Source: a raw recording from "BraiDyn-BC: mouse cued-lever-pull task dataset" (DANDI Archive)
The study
25 water-restricted, head-fixed mice were trained over 15 sessions to pull a lever with the right forelimb within 1 s of a tone and hold it for a water drop, during wide-field cortical imaging and behavioural recording.

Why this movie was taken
It is one of many recordings collected to relate cortex-wide activity to movement and learning; this excerpt was not chosen for its content. Male VGluT1-Cre::Ai162 mouse VG1-GC#116, 119 days old, awake, training day 14. GCaMP6s in excitatory neurons reports population calcium, not single cells, through the intact skull. Olfactory bulbs at top, visual cortex at bottom, left hemisphere on the left. Left panel: blue-excited fluorescence, motion-corrected. Right panel: blue minus violet dF/F against each pixel's 25th percentile in this clip, -3.6% (black) to +19.0% (white); some blood-flow signal may remain on vessels. 199 frames, 0-59.4 s, 9 raw frames averaged into each (about 0.3 s); no scale. Tone 3.9 s (0.2 s long, successful pull), water 4.2 s; licks 4.0-7.4, 8.1-8.3 s; lever pulling 0.3, 4.1-9.0, 11.7-14.3, 15.8-16.9 s, then short bouts to 58.6 s, the longest 44.3-46.6 s. Load-sensor movement is highest at 4-10 s, and raised again at 44-46 s.

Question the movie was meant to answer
Does activity across the dorsal cortex change around the tone, pulls, licking and reward, and if so where and when?

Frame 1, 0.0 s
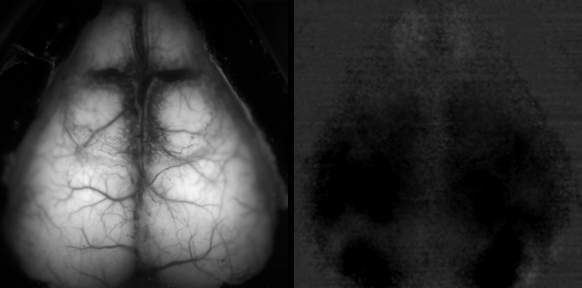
The dorsal cortex of an awake, trained mouse is seen here through intact skull, from the olfactory bulbs and frontal motor areas back through somatosensory cortex to retrosplenial cortex along the midline and visual cortex behind. VGluT1-expressing excitatory neurons carry GCaMP6s, which brightens when spiking and synaptic input raise their calcium. Each pixel pools many cell bodies and their neuropil, probably weighted toward the upper layers, and GCaMP6s's slow decay stretches brief volleys over a second or so. From other work, a cued forelimb movement recruits motor and forelimb somatosensory cortex, with arousal, licking and whisking spreading activity much further; the coming tone, pull and water reward test whether that happens here.

At this moment, before the tone, the cortex is in a low-activity state. Lateral somatosensory and parts of visual cortex sit below their own low reference level, in roughly matching patches on both hemispheres, while the midline and posterior medial cortex lie nearer to it and the olfactory bulbs slightly above. The bilateral symmetry suggests shared input or brain state rather than a one-limb command. The mouse is probably quiet and waiting, although residual haemodynamic signal could deepen these dips, and a short lever movement is logged at 0.3 s.

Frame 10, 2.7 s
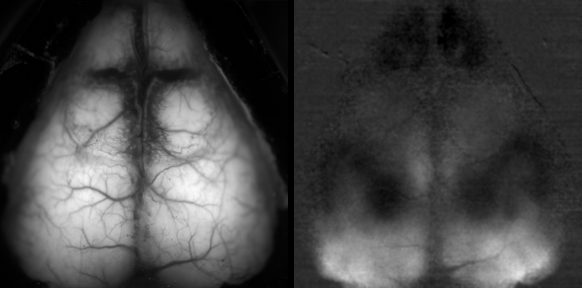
Before any tone, the cortex passes through two separate bilateral activations, so the low state in the first note was a brief trough, not a sustained quiet baseline. By 0.6 s, excitatory populations in a band of somatosensory cortex brighten on both sides, peak near 0.9 s (about 6–7% in the probable forelimb area) and fade by 1.8 s. This follows the small lever movement at 0.3 s, so limb or body feedback may contribute, but the symmetry argues against a purely right-forelimb response. The olfactory bulbs rise too and stay bright slightly longer, perhaps from a bout of sniffing, then fall below reference.

Activity then shifts to the back of the brain. Until 2.4 s visual cortex shows only a weak, right-sided signal; by 2.7 s it has jumped to about 10% on both sides, within one 0.3 s step. A midline patch joins it, stronger on the left. It lies level with forelimb somatosensory cortex and is separate from a retrosplenial rise further back, so it is more likely posterior secondary motor or cingulate cortex, which can respond to visual input in other mice (PMC4458613). Somatosensory cortex stays low. The rapid rise favours neuronal calcium over blood flow. With no logged tone, pull or lick, it is probably spontaneous or arousal-linked, though an unrecorded visual input remains possible.

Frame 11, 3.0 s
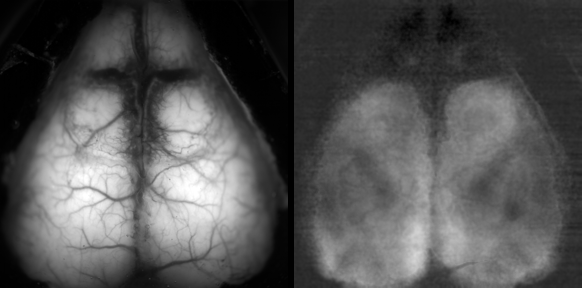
Before the tone, the posterior activation gives way to a near cortex-wide one. Within about 0.3 s, excitatory populations in motor and frontal cortex brighten on both sides, and the somatosensory areas that had been in a trough rise too, leaving only darker patches in each hemisphere. The strongest signal moves to posterior medial cortex, probably retrosplenial and adjoining medial visual areas. Much of visual cortex has already dimmed from its 2.7 s peak, although its lateral edges stay bright.

The olfactory bulbs remain below reference while the cortex brightens, so a simple change in illumination is unlikely, and the speed again favours calcium over blood flow. The order, visual first and then medial and frontal, could reflect a travelling spontaneous wave through corticocortical connections, or a brain-wide arousal shift reaching areas at different times. No pull or lick is logged here, so this frontal activity cannot be assigned to the cued movement; anticipation or unlogged whisking or posture changes remain possible.

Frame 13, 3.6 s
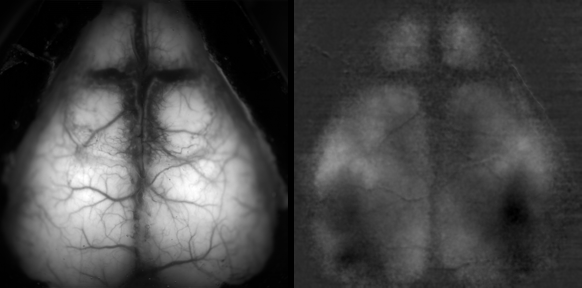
The near cortex-wide activation proves brief. By 3.3 s, excitatory populations in frontal, medial and posterior cortex have dimmed, while a lateral band, probably anterior somatosensory cortex serving the face and perhaps the forelimb, keeps its signal and brightens by 3.6 s on both sides, more strongly on the left. Just behind it, posterior somatosensory and lateral visual territory sinks below reference, deepest in the right hemisphere. The olfactory bulbs switch from below to above reference only between 3.3 and 3.6 s.

This lateral band rising with the bulbs resembles the 0.6–0.9 s event, so it may be a recurring network state, perhaps tied to sniffing or whisking, which is not logged here. It begins before the tone, logged pull and licks, so it cannot be a tone response; preparation or anticipation remains possible. Reduced drive or local inhibition could produce the dark zones, but vessel outlines now visible suggest that blood-flow signal or slight movement contributes.

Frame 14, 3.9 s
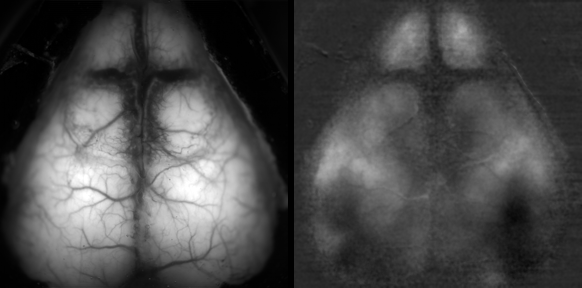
Around tone onset, the cortex continues the state it entered at 3.6 s rather than starting an obviously new one. The olfactory bulbs change most, roughly doubling from about 4% to 8% and almost equally on both sides. Their VGluT1-expressing mitral and tufted cells are probably driven by a sniff; in awake head-fixed mice, odour-evoked mitral and tufted activity can be predicted from sniff timing (PMC3610170). Feedback axons from olfactory cortex could add calcium signal.

The lateral somatosensory band strengthens on both sides and extends somewhat toward the midline. A compact focus in the probable left forelimb area now stands out, slightly ahead of its right partner (about 10% against 8%), while lateral frontal cortex brightens only slightly. Medial motor cortex barely changes and posterior medial cortex dims, so this is a redistribution, not global arousal-like brightening. The right posterior trough persists.

The bulb and band rises began before the tone, so the tone did not start them. This 0.3 s average probably includes the tone, the first lick and the start of the pull, so a small added response cannot be excluded. Bright vessel outlines suggest residual blood-flow signal.

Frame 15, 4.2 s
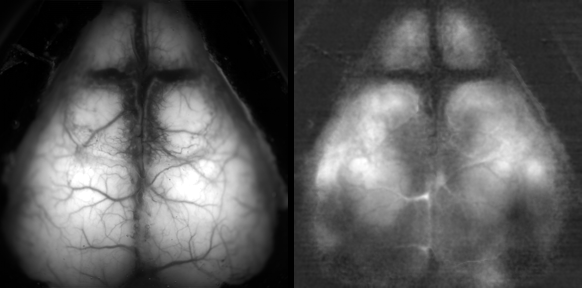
In the 0.3 s step after the tone, lateral frontal and motor cortex join the already active somatosensory band. Excitatory populations now form a bright arc in each hemisphere, from the front of frontal cortex back to somatosensory cortex, while medial motor and most posterior medial cortex stays low. Lateral frontal cortex has more than doubled, to about 15% on the left and 11% on the right. This fits the start of action: licking is logged from 4.0 s and the pull from 4.1 s. Anterior lateral motor and orofacial areas probably support licking on both sides. The stronger, patchier left arc, with a compact somatosensory focus behind it, could add drive or feedback from the right forelimb, but the left bias began before the tone and whisker or face input could contribute.

Tone, pull and licking overlap too closely to separate, and water has only just arrived, so reward is an unlikely cause. The olfactory bulbs stay active but do not rise further, and the right posterior trough partly fills. Sharp brightening along midline vessels probably reflects residual blood-flow signal, whereas the broad arc is better explained by calcium.

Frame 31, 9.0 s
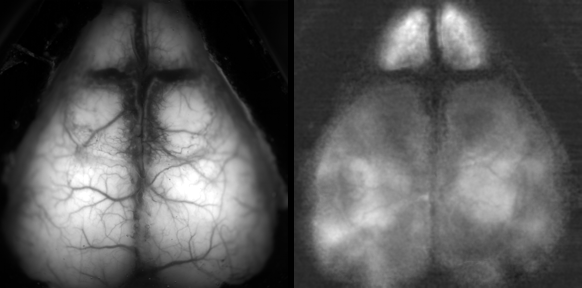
Excitatory populations reach their strongest activity as the action begins, hold that pattern through drinking and lever holding, then switch state as the bout ends. At 4.5–4.8 s lateral frontal cortex is near 15% and the face and forelimb somatosensory areas near 18% on both sides. The frontal arcs then wax and wane, falling to about 7% by 5.7 s and partly recovering by 6.6–7.2 s. A patch behind them, probably hindlimb–trunk somatosensory and adjoining parietal cortex, climbs to about 13% on both sides and persists, perhaps reflecting body movement and posture. The two forelimb-area foci are nearly equal at 4.5 s; the left stays high longer, to about 5.1 s. Both flare at 7.5 s, the left brighter, so right-forelimb feedback may add to a largely bilateral drive.

The lateral posterior troughs deepen during licking and fill by 9.0 s, when frontal activity has faded and left posterolateral cortex, probably lateral visual or neighbouring somatosensory, brightens. The olfactory bulbs are quiet from 5.1 to 6.6 s, especially the left, then climb steadily from 8.1 s as licking ends, perhaps because sniffing resumes. Reward itself cannot be separated from licking. Bright midline vessels fade by 9.0 s, consistent with residual blood-flow signal.

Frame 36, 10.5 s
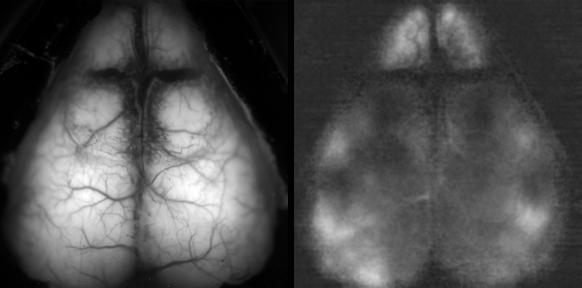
Excitatory populations leave the action-related state as the lever bout ends and general movement subsides. The hindlimb–trunk and parietal patches are still bright at 9.3 s (about 11%), then decline steadily, to about 7% at 9.9 s and 5% at 10.5 s. A fall over about a second may combine gradually easing drive with GCaMP6s decay. Falling body feedback is the likely reason, supporting the earlier link to posture and movement.

Activity withdraws to the lateral cortex. The left posterolateral focus gains a right partner by 9.3–9.6 s, both near 15%, and both outlast the parietal signal. They may lie in lateral visual, neighbouring auditory or posterior barrel cortex, so the earlier label is uncertain. Smaller anterior lateral foci, probably face somatosensory, stand out on both sides from 9.9 s, while left posterior visual cortex stays active at about twice the right-sided signal. A medial frontal patch brightens slightly and briefly, mainly on the left, at 9.6 s.

The olfactory bulbs are strongest at 9.3–9.9 s, more so on the left, then dim, consistent with a sniffing bout easing.

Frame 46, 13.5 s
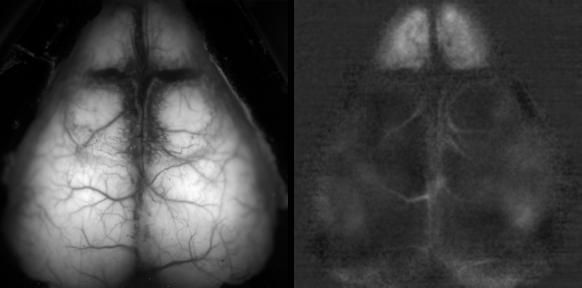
Excitatory populations answer a new, uncued lever bout with a brief bilateral somatosensory activation. The lateral and posterior foci first ease, with a weaker right posterior partner visible by 11.1 s, and the olfactory bulbs dim. Between 11.4 and 12.0 s, spanning lever onset at 11.7 s, activity spreads across lateral somatosensory cortex on both sides, with a weaker rise in frontal cortex, while the bulbs brighten again.

With no tone, water or logged licks here, this response needs none of them. Its symmetry suggests whisking, sniffing, posture or arousal accompanying the pull rather than right-forelimb feedback alone. It contracts to patches by 12.6–12.9 s, and by 13.5 s much of the cortex is near or below reference although the lever bout lasts until 14.3 s, so it follows onset better than holding. The right posterolateral focus persists weakly, and the bulbs peak around 12.6–12.9 s, outlasting the cortex.

Midline vessels flare at 12.0 s, so movement or blood-flow signal probably adds to the broad rise.

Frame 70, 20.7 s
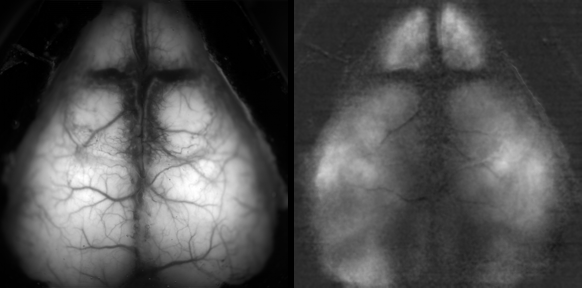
Excitatory populations cycle through activations that need no tone, reward or licking, ending in one as widespread as the cued response but weaker. Somatosensory patches rise on both sides by 14.7 s, just after the lever bout ends, and the left dominates at 15.0 s. Near the next bout's onset (15.9 s) the left focus still leads, compatible with right-forelimb feedback, but by 17.1 s the signal is broad and bilateral, suggesting whole-body movement, whisking or arousal. It has collapsed by 18.3 s.

Between 18.6 and 19.5 s, paired medial frontal foci, probably motor cortex, brighten with lateral somatosensory patches while the olfactory bulbs are at or below reference, so frontal activation does not require bulb activity. Brief lever bouts follow at 19.5 and 20.7 s. Activity builds from 20.1 s, and by 20.7 s the bulbs rebound and bright arcs span frontal to lateral somatosensory cortex, with the midline low. Vessels now look dark against them, favouring calcium in tissue over vessel signal.

These arcs form without logged licks, so licking is not required for the pattern. Lateral frontal cortex reaches only about 6–7% here, less than half its level during licking at 4.5 s, so licking could still strengthen the frontal part.

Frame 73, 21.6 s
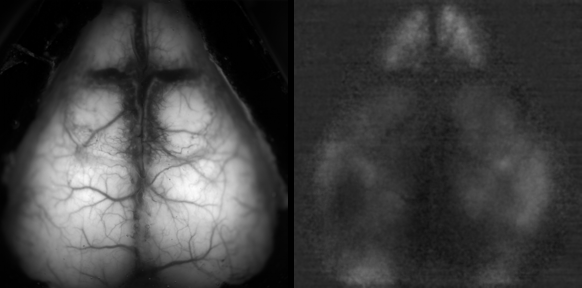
Excitatory populations sustain the bilateral frontal-to-somatosensory activation for only about another 0.3 s, then shut it down together. At 21.0 s the right somatosensory focus strengthens slightly while the left lateral edge already fades. Both arcs then dim sharply through 21.3 s, leaving weak remnants at 21.6 s. A fall this quick, given GCaMP6s's slow decay, suggests that spiking dropped abruptly across linked areas, probably as a shared movement or arousal drive ended, though residual blood-flow signal could steepen it.

The shutdown is uneven. In left posterior somatosensory cortex, probably the barrel field, a dark pocket deepens from 21.0 s while an arch of neighbouring cortex stays active around its front and sides. The right lateral band fades less. Less whisker input or local inhibition could explain the pocket; neither is measured here. Visual cortex keeps posterior patches, stronger on the left, so it is partly independent of the arcs. The olfactory bulbs dim after 21.0 s but remain relatively active, compatible with sniffing easing.

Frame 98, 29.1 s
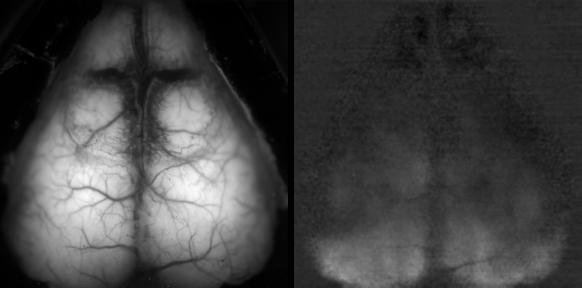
Excitatory populations alternate between bilateral network states without a tone, reward or logged licks; some follow short lever bouts, and the interval ends with a visual-cortex activation like that at 2.7 s. With the olfactory bulbs below reference at 22.8 and 25.2 s, paired medial frontal patches, probably motor cortex, are active with posterolateral foci. After the 23.1 s bout, somatosensory cortex rises briefly on both sides (about 5% at 23.4 s), and the bulbs peak modestly at 24.0 s, when the cortex has already dimmed; bulb activity can outlast a small cortical event. After the 25.6–26.0 s bout, bulbs and somatosensory cortex rise together to 26.7 s, forming a partial ring around a dimmer centre on the right, perhaps within or beside the barrel field, while frontal cortex stays weak. Limb or body movement with whisking and sniffing could produce this.

By 27.9 s this has collapsed to a right lateral remnant. At 28.5 s, before the bout logged at 28.9 s, visual cortex jumps from near reference to about 10% on both sides with a fairly sharp front border, while somatosensory cortex lies in troughs. Retrosplenial cortex joins it, with a left medial patch further forward, probably posterior secondary motor or cingulate cortex. By 29.1 s it is already fading. The areal border and dark vessels favour tissue calcium; internal state, eye movement or unrecorded visual input could drive it.

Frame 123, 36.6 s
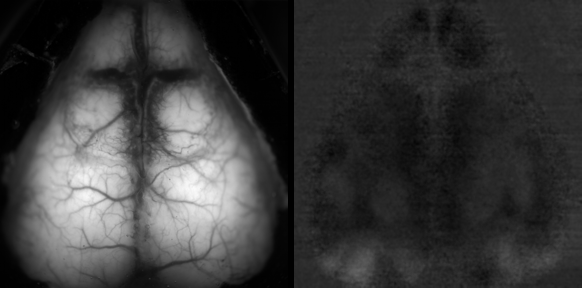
Excitatory populations repeat the visual activation more strongly, then pass through medial, somatosensory and posterior states with no tone, reward or logged licks. By 30.3 s the previous visual activation is gone, leaving bilateral troughs in posterolateral cortex. At 30.6 s visual cortex jumps from near reference to about 13% on both sides, more than halves by 30.9 s and sinks below reference by 31.5 s. Retrosplenial and adjoining medial cortex, already rising, peaks at 31.2 s (about 8% on the left). This order fits visual cortex passing activity to retrosplenial cortex, which responds to visual input in other mice (PMC4458613), but internal state or eye movement could drive both; lateral frontal cortex rises only about 2%.

A lever bout at 31.6–31.8 s is followed by bilateral forelimb and hindlimb–trunk somatosensory activity, peaking at 32.4 s, and by an olfactory bulb peak at 32.7 s, while visual cortex stays at its floor. A weaker retrosplenial pair returns by 34.2 s, and another somatosensory rise accompanies the 34.8 s bout. By 35.4 s activity has moved to parietal and posterolateral cortex, stronger on the right, with posterior visual patches; only those patches stand out at 36.6 s. Frontal arcs never form, so these short bouts did not evoke them.

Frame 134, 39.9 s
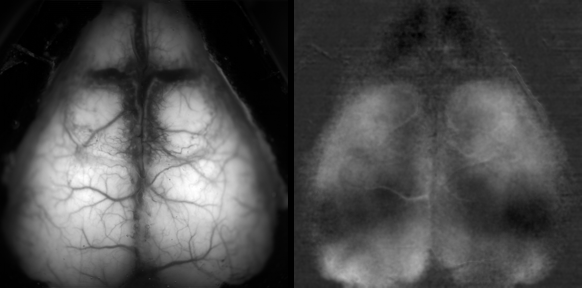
Excitatory populations replay the back-to-front sequence of 2.7–3.0 s, again without a tone, reward or logged licks. First, around a brief lever bout at 37.1 s, forelimb, hindlimb–trunk and parietal cortex brighten on both sides by 37.2 s while visual cortex falls below reference. At 37.8 s the olfactory bulbs peak weakly and lateral somatosensory cortex has joined, leaving a dimmer centre, perhaps barrel field; body movement with whisking and sniffing could drive this. It fades by 38.4 s.

The pattern then inverts. Visual cortex rises from 38.7–39.0 s and is intense by 39.3 s, more so on the left, with a left medial patch, probably posterior secondary motor or cingulate cortex, while the formerly active somatosensory and parietal territory drops into deep troughs. Retrosplenial cortex peaks at 39.6 s as frontal cortex begins to rise. By 39.9 s visual cortex has dimmed, and frontal and lateral somatosensory cortex have lit up on both sides, with the bulbs low.

This recurrence favours a repeatable internal sequence, perhaps an arousal shift or corticocortical propagation, over a chance pairing. A lever bout begins at 40.0 s, after the frontal rise has started, so the frontal phase could include movement preparation. Bright vessels at 39.9 s suggest some residual blood-flow signal.

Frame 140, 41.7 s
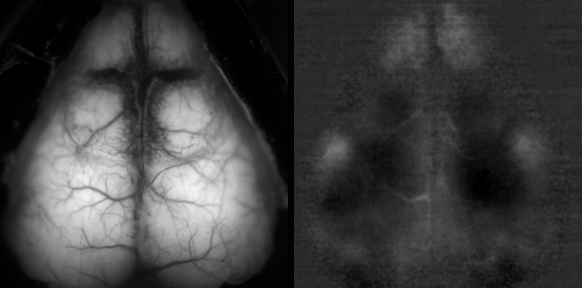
Excitatory populations carry the sequence one step further as a lever bout runs from 40.0 to 40.8 s: after the visual and frontal phases, activity sweeps back into somatosensory cortex and then contracts as the bout ends. Visual cortex fades as the lateral band strengthens at 40.2 s. By 40.5–40.8 s, face and forelimb areas reach about 12% and activity extends into hindlimb–trunk and parietal cortex on both sides, curving around a dim lateral centre (perhaps barrel field), while frontal cortex weakens. The olfactory bulbs switch from low to bright between 40.2 and 40.5 s, so limb feedback with sniffing, whisking or body movement is a plausible drive.

The right parietal patch fades first, and by 41.4 s mainly paired anterior lateral foci remain, probably face somatosensory cortex. At 41.7 s these dim, and the recently active medial somatosensory territory sinks below reference. Reduced drive or inhibition could cause this, but delayed blood-flow signal may deepen it.

A similar visual, frontal, then lateral-plus-bulb order preceded the tone at 2.7–3.6 s, shortly before the cued pull. Its return here without a tone, again around a pull, makes tone-specific preparation less likely for that earlier band, but leaves movement-related preparation or arousal open.

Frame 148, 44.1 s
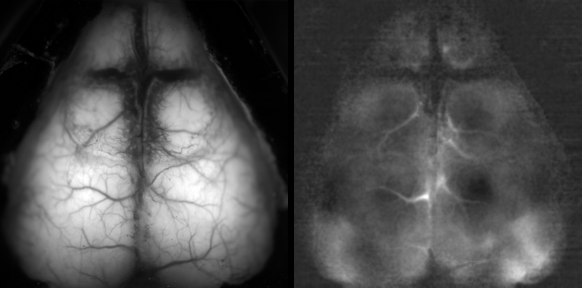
Excitatory populations produce one sharp visual pulse followed by a frontal one, then a second, looser pair, before shifting to a broader state as the longest late lever bout begins. By 42.0 s the olfactory bulbs and lateral foci have dimmed, and hindlimb–trunk and parietal cortex lies in deep troughs on both sides. At 42.3 s visual cortex jumps to about 12–15% on both sides with retrosplenial cortex; lateral frontal cortex peaks one step later, at 42.6 s, as visual cortex fades. By 43.2 s visual patches are below reference. No lever bout, somatosensory rise or bulb rise accompanies this pair, so the sequence can stop before its somatosensory phase. Frontal foci return by 43.5 s, this time before visual and retrosplenial cortex brighten at 43.8 s, so the back-to-front order is not fixed.

At 44.1 s the troughs largely fill, frontal foci blend into a diffuse rise, and lateral visual cortex stays bright, more on the right. Movement is raised from about 44 s and the pull is logged at 44.3 s, so arousal, posture or movement preparation could drive this. No compact left forelimb focus appears. Flaring vessels suggest that residual blood-flow signal inflates the rise.

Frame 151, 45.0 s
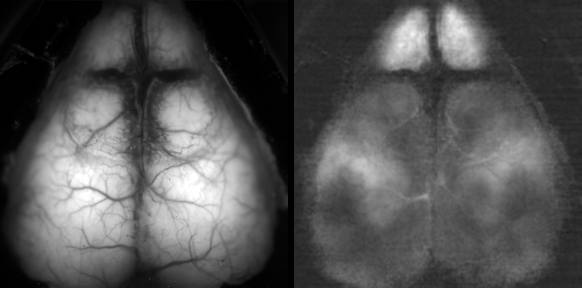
As the lever bout starts, excitatory populations hand activity from visual cortex to somatosensory cortex. At 44.4 s lateral visual cortex is still bright, especially on the right, while a somatosensory band rises on both sides (about 10% in the probable forelimb areas); by 44.7 s the band is strong and visual cortex is fading. The band arches around a dim lateral centre, perhaps barrel field, and extends weakly back toward hindlimb–trunk and parietal cortex, filling the right-hemisphere trough. Frontal cortex stays near 5%, so this pull does not recruit the strong frontal arcs seen after the tone.

The left band looks more compact and holds slightly better at 45.0 s as the right eases. Right-forelimb feedback could add to a bilateral drive from whisking, posture or arousal. The olfactory bulbs climb within 0.6 s and stay intense, probably with sniffing.

Visual and frontal activity again precedes this lateral-plus-bulb phase, as at 2.7–3.6 and 39.3–40.8 s. But the band and bulbs also rose around the 37.1 s bout, when visual cortex was low, and neither followed the visual pulse at 42.3 s, when no bout was logged. Their timing therefore fits the pull, or the movement around it, better than the visual phase. Vessels fade as the band rises, favouring tissue calcium.

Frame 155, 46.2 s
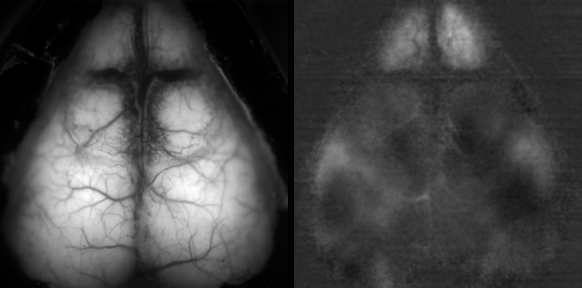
Excitatory populations sustain the somatosensory band for about another 0.6 s, then shut it down before the lever bout ends at 46.6 s, and sooner on the right. The band is strongest on both sides around 45.3 s, still arching around its dim lateral centre, and remains clear at 45.6 s. By 45.9 s it is falling fast, and at 46.2 s mainly paired anterior lateral foci remain, probably face somatosensory cortex. The left forelimb area keeps about 5% at 46.2 s, when its right partner is back at reference. The lever is still pulled, so right-forelimb feedback could support this left-sided tail.

Most of the loss is close to when the raised movement ends (about 46 s), so falling whisker, postural or arousal drive fits better than lever holding for the bilateral part, as in the 11.7–14.3 s bout. The olfactory bulbs dim at the same step but stay active, more on the right by 46.2 s, compatible with sniffing easing. Right lateral somatosensory cortex, probably around the barrel field, falls just below reference, from reduced drive, inhibition or delayed blood-flow signal, while weak posterior visual patches emerge.

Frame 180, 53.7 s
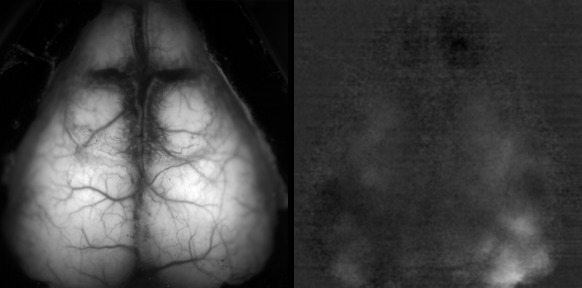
Excitatory populations alternate between visual and somatosensory activity after the long lever bout, with no tone, reward or logged licks, and the somatosensory phases track short lever bouts. By 47.4 s right visual cortex is strongly active while left posterolateral cortex lies in a trough. From 48.0 s, and most strongly at 48.6 s, lateral somatosensory and parietal cortex brighten broadly on both sides around the bout at 48.4–48.6 s, then most of the cortex falls near or below reference by 49.8 s. A left posterolateral focus leads from 50.7 to 51.3 s. After the 51.5–51.9 s bout, both hemispheres brighten to a somatosensory peak at 52.2 s, which becomes a ring around a dim centre at 52.5 s; by 53.7 s this gives way to right-dominant patches, probably in primary and higher visual areas.

The olfactory bulbs peak just after both somatosensory events and fall below reference at 53.7 s, again compatible with sniffing joined to body movement or whisking. The centre was active at 48.6 s, so its dimness reflects changing activity rather than a fixed optical gap.

The one-sided visual activity is hard to explain by global arousal alone; lateralised visual input, eye movement or local spontaneous activity could contribute.

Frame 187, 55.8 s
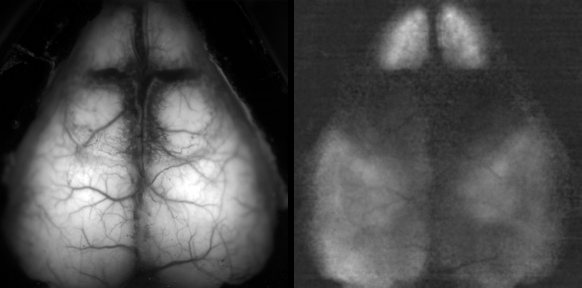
Excitatory populations move from right visual activity into a strong somatosensory-plus-bulb event as a lever bout runs from 54.8 to 55.8 s, then recruit visual cortex again. The right visual patches fade from 54.0 s while a faint arc from medial frontal to lateral somatosensory cortex forms on both sides by 54.3–54.6 s, with the olfactory bulbs still at or below reference; lateral frontal cortex hardly changes, so there is no clear frontal phase.

By 55.2 s the somatosensory field rises on both sides, and by 55.5 s it is strong (about 9% in the forelimb areas), with a fairly sharp rear border and weak frontal cortex. Its centre fills, more completely on the left, perhaps because whisker input or arousal is broader than in the earlier rings. The bulbs climb in step to an intense peak at 55.8 s, again compatible with sniffing.

At 55.8 s the somatosensory field is still near its peak and activity extends into visual cortex, more strongly on the left. Visual activation therefore does not require quiet bulbs; arousal or the body movement around this bout could contribute. Midline vessels brighten slightly at 55.2 s, but later look dark against the tissue, favouring calcium.

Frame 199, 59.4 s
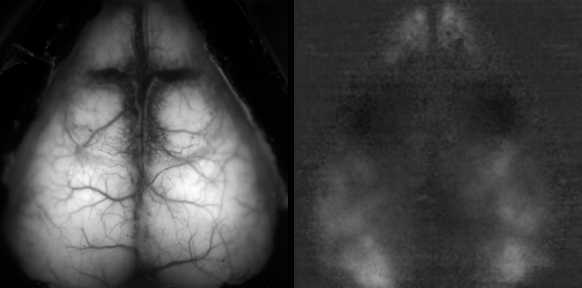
Excitatory populations complete one more visual-to-somatosensory cycle, again without tone, reward or logged licks. The somatosensory field contracts by 56.4 s mainly to anterior lateral foci, probably face cortex, as the olfactory bulbs dim, while left visual cortex stays active. Visual cortex is active on both sides at 57.0 s, more strongly on the right, beside a deep right lateral trough. This fades by 58.2 s, leaving a left posterolateral focus and at most a faint, diffuse frontal rise.

By 58.8 s somatosensory cortex and the bulbs brighten together on both sides, just after the last lever bout (58.3–58.6 s); limb movement, whisking, sniffing or body movement could drive both. By 59.4 s this has shrunk to posterolateral strips and paired visual patches. Lateral frontal cortex sinks slightly below reference, so reduced drive, inhibition or delayed blood-flow signal may contribute.

Across the clip, uncued lever bouts are consistently accompanied by a bilateral somatosensory rise and an olfactory bulb rise, with no consistent change in frontal or visual cortex. The cued pull with licking stands out for strong, sustained frontal activity, but frontal-to-somatosensory arcs also form without a cue, and a single trial leaves tone- or reward-specific responses unproven.

